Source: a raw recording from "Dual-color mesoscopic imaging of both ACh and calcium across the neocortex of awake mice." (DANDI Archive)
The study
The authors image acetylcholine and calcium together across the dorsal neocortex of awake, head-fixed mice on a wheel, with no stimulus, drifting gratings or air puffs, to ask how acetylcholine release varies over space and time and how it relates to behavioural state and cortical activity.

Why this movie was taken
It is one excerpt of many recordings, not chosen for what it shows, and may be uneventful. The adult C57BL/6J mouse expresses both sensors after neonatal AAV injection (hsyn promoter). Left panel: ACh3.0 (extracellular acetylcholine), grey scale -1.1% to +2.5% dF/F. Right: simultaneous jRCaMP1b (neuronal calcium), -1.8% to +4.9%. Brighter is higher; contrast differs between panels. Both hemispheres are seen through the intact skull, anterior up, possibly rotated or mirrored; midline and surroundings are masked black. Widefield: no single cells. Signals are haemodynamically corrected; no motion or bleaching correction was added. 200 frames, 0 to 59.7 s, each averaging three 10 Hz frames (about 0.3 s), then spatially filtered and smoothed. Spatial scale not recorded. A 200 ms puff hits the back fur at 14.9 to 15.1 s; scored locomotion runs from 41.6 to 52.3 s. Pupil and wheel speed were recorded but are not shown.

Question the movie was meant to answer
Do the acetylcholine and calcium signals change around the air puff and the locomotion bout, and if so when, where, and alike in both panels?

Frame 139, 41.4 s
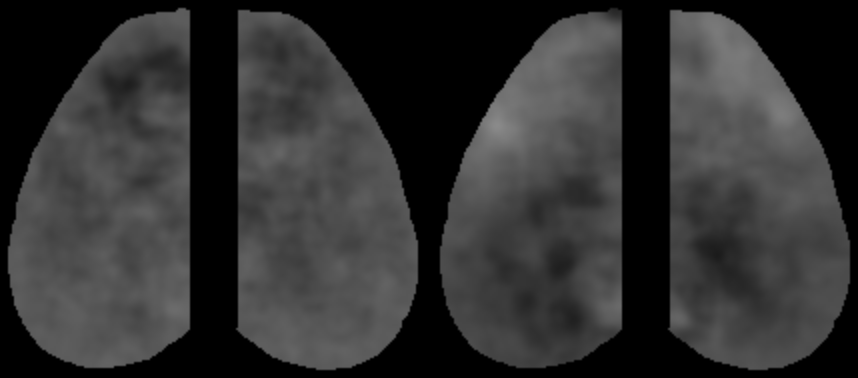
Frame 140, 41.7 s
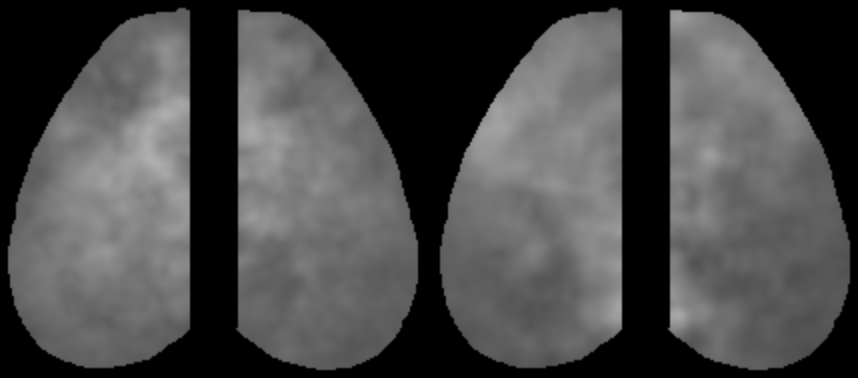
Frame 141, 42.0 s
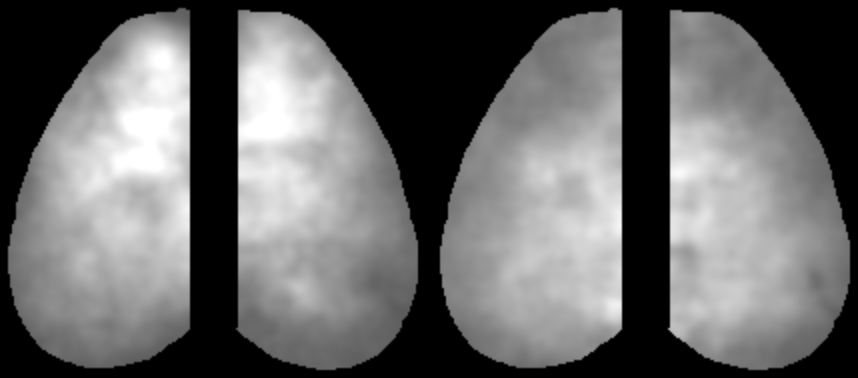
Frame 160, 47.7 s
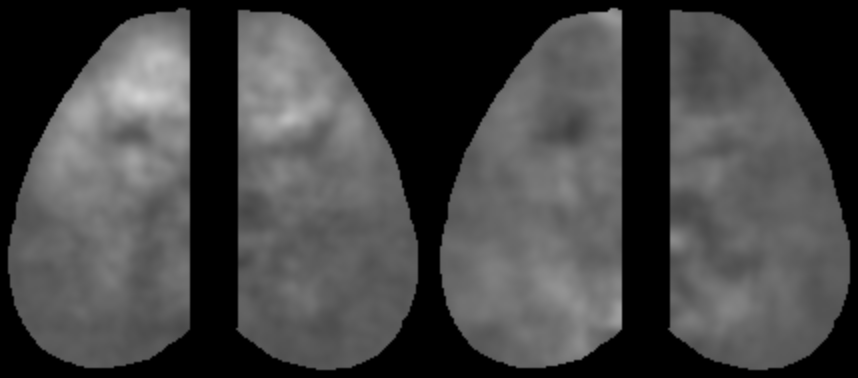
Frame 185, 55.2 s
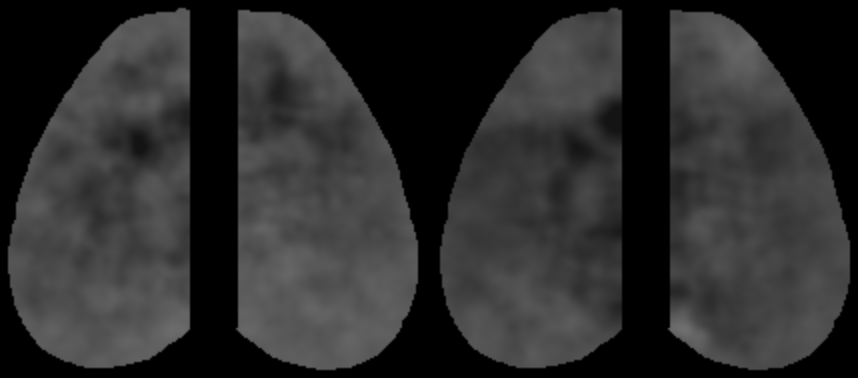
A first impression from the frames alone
A frontal acetylcholine zone swings in both directions, largely apart from posterior cortex, around the run. Seen: the same frontal zone, with a fairly abrupt posterior border, is darker than parietal cortex before the run (30.6, 35.7, 37.5, 40.8 and 41.4 s). It becomes the brightest region during the run (44.1, 45.9, 47.7 and 51.0 s), and is among the darkest at 54.3 s. Strong pulses at 12.3, 15.0 and 33.0 s instead cover frontal and parietal cortex together. Known: basal forebrain neurons have topographic cortical targets. Inference: a shared phasic mode may coexist with a separate slow frontal mode that is withdrawn in quiet and recruited by running. The notes describe the plateau but do not link it to the earlier frontal lows. Only one run is shown, another recording of this mouse reportedly lacked the plateau, and regional blood volume could also produce such a pattern.

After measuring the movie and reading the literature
Frontal acetylcholine signal departs from posterior cortex
In awake mice, a frontal patch of cortex adds its own slower ups and downs of acetylcholine-sensor light to a shared whole-cortex signal, often rising when the mouse runs, but a matching boundary in the calcium channel and missing blood-flow controls leave it unproven that acetylcholine is the cause.

The tests that would identify the cause cannot be run on these clips: the violet reference, uncorrected fluorescence, a mutant sensor and face motion are absent. One available test came out against independence. When lagged frontal and parietal calcium are regressed out of the frontal acetylcholine excess, the running effect is no longer significant in any of five movies (main 0.85 to 0.14). That regression may also remove genuine acetylcholine tied to activity.

What the first reader saw is there. Frontal minus parietal ACh3.0 was -0.33% in the eight seconds before the run, outside equal blocks of the first 28 s, +0.79% in the plateau, and about -0.2% afterwards. The last leg is weakest and spreads to parietal cortex. Both hemispheres agree. Higher frontal gain is insufficient, since seven frames have posterior cortex positive and frontal cortex at or below zero. The pre-run and plateau maps are near mirror images once the shared pattern is removed (-0.83).

Across six movies and three mice, the ACh signal has a posterior frontal border at rows 121-139, steeper than in smooth random fields in 6 of 6. I do not count the similarity of component maps between movies, because smooth fields give it too (0.97 against 0.98). In this movie the border is weak in the first half. Calcium has a border in a similar place, so anatomy, local activity, blood or optics could set it.

Running raises the frontal excess over rest in 4 of 5 movies with running, and at 7 of 9 further testable bouts. Individually, 3 of 5 movies pass a circular-shift test. The same mouse's spontaneous session goes the other way: high at rest, lower in the next run. A quiet low precedes 6 of 10 testable runs. The quick collapse at the stop occurs at 4 of 9 offsets, and the excess rises at 3. So 'recruited by running' is usual, not a rule, and 'withdrawn in quiet' rests on a session baseline.

Blood flow remains the main technical rival. The excess lags mean calcium by about a second in three movies, vessel-like lines cross the zone, and GFP shows area-dependent locomotion signals. Against it are the opposite calcium sign in runs and published ACh3.0 run-onset responses three-fold above GFP in visual cortex. Cause is untested.

The record announces spatially heterogeneous acetylcholine, and the nearest paper I opened describes shared plus separate cholinergic axon activity. What may be new is the border and the dissociation from running; the source paper could not be opened to check. I rate it a real observation of a known kind.

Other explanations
1. Residual haemodynamic signal, or another signal common to both channels (about 0.35 as a major contributor). For: calcium has a similar border and lagged calcium accounts for most of the run contrast; g lags mean calcium by 0.9-1.5 s in main, other4, other3; vessel-like lines cross the zone at frames 154 and 160; PMC12119086 shows region-dependent GFP changes at locomotion onset; ACh and calcium g co-vary in other4 (0.65) and other3 (0.44). Against: opposite sign to calcium in runs; fast main offset; that paper found ACh3.0 at run onset three-fold above GFP in V1, two-photon.
2. Local frontal activity drives or accompanies ACh, with no separate cholinergic channel. For: frontal ACh and frontal calcium peak at lag 0, r 0.66-0.82 in 6 of 6, much of it the shared mode; regression result above. Live, about 0.4, overlapping with the best explanation.
3. One global acetylcholine signal with higher frontal gain. Insufficient.
4. Generic anterior-posterior PCA gradient. It does explain the similarity of PC2 maps; it does not explain the steep border.
5. Motion, focus or skull (frontal/parietal bone suture, headpost). Not testable from masked dF/F; a common border in both channels fits it. About 0.1.
6. Whisking, grooming or face movement as the real regressor. Not testable here; fits the rest episodes in other4 and other6.

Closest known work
Nearest opened: PMC10238096 (passages). Two-photon cholinergic axons show a broad shared behavioural-state signal plus a subpopulation with activity independent of measured state. Same: shared plus separate parts. Different: no frontal border; it warns that movement-related decorrelation may reflect measurement limits. Left as new: only the frontal border in ACh3.0 and its occasional dissociation from running, both with the controls missing.
Lohani et al. 2022 (not openable, no PMC text): same data; by the record and citing papers, heterogeneous ACh over anterior and posterior cortex.
PMC8654357 (opened, passages): rostral and caudal basal forebrain cholinergic neurons differ in tracking pupil and orofacial movement; a possible source, not cortical maps.
PMC12119086 (opened, passages): haemodynamic signals in GFP and ACh3.0; main rival.
PMC10120783 (opened, passages): calcium; anterior M2 differs from other areas around spontaneous locomotion.
PMC11281783 (opened, passages): cholinergic axons in V1 as a binary locomotion signal; one area.

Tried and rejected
Gain-only model (insufficient). PCA gradient null: rejected for the border step but not for between-movie PC2 similarity, which I no longer use as evidence. PC2 of the first 28 s of main is not a clean frontal mode (3% of variance; plateau -0.75, pre-run +0.39; PC3 +0.53 and -0.72), although PC2 of the two movie halves agree on the strip (0.93), a value smooth fields may also give. 'Slower than posterior': autocorrelation of g exceeds parietal at 0.9 s in 6 of 6 but at 3 s in only 4 of 6. Fast offset as a general rule: fails in 5 of 9. Calcium independence: not supported. Display, averaging and excerpting: three-frame averaging (0.3 s), 3x3 median and 2 px smoothing act alike over the panel and blur borders rather than make one; clipping is small; the haemodynamic correction upstream could create regional residuals; the 60 s excerpt holds one run and its session baseline sets what counts as below zero. Motion not measurable from masked dF/F. Source paper could not be opened.

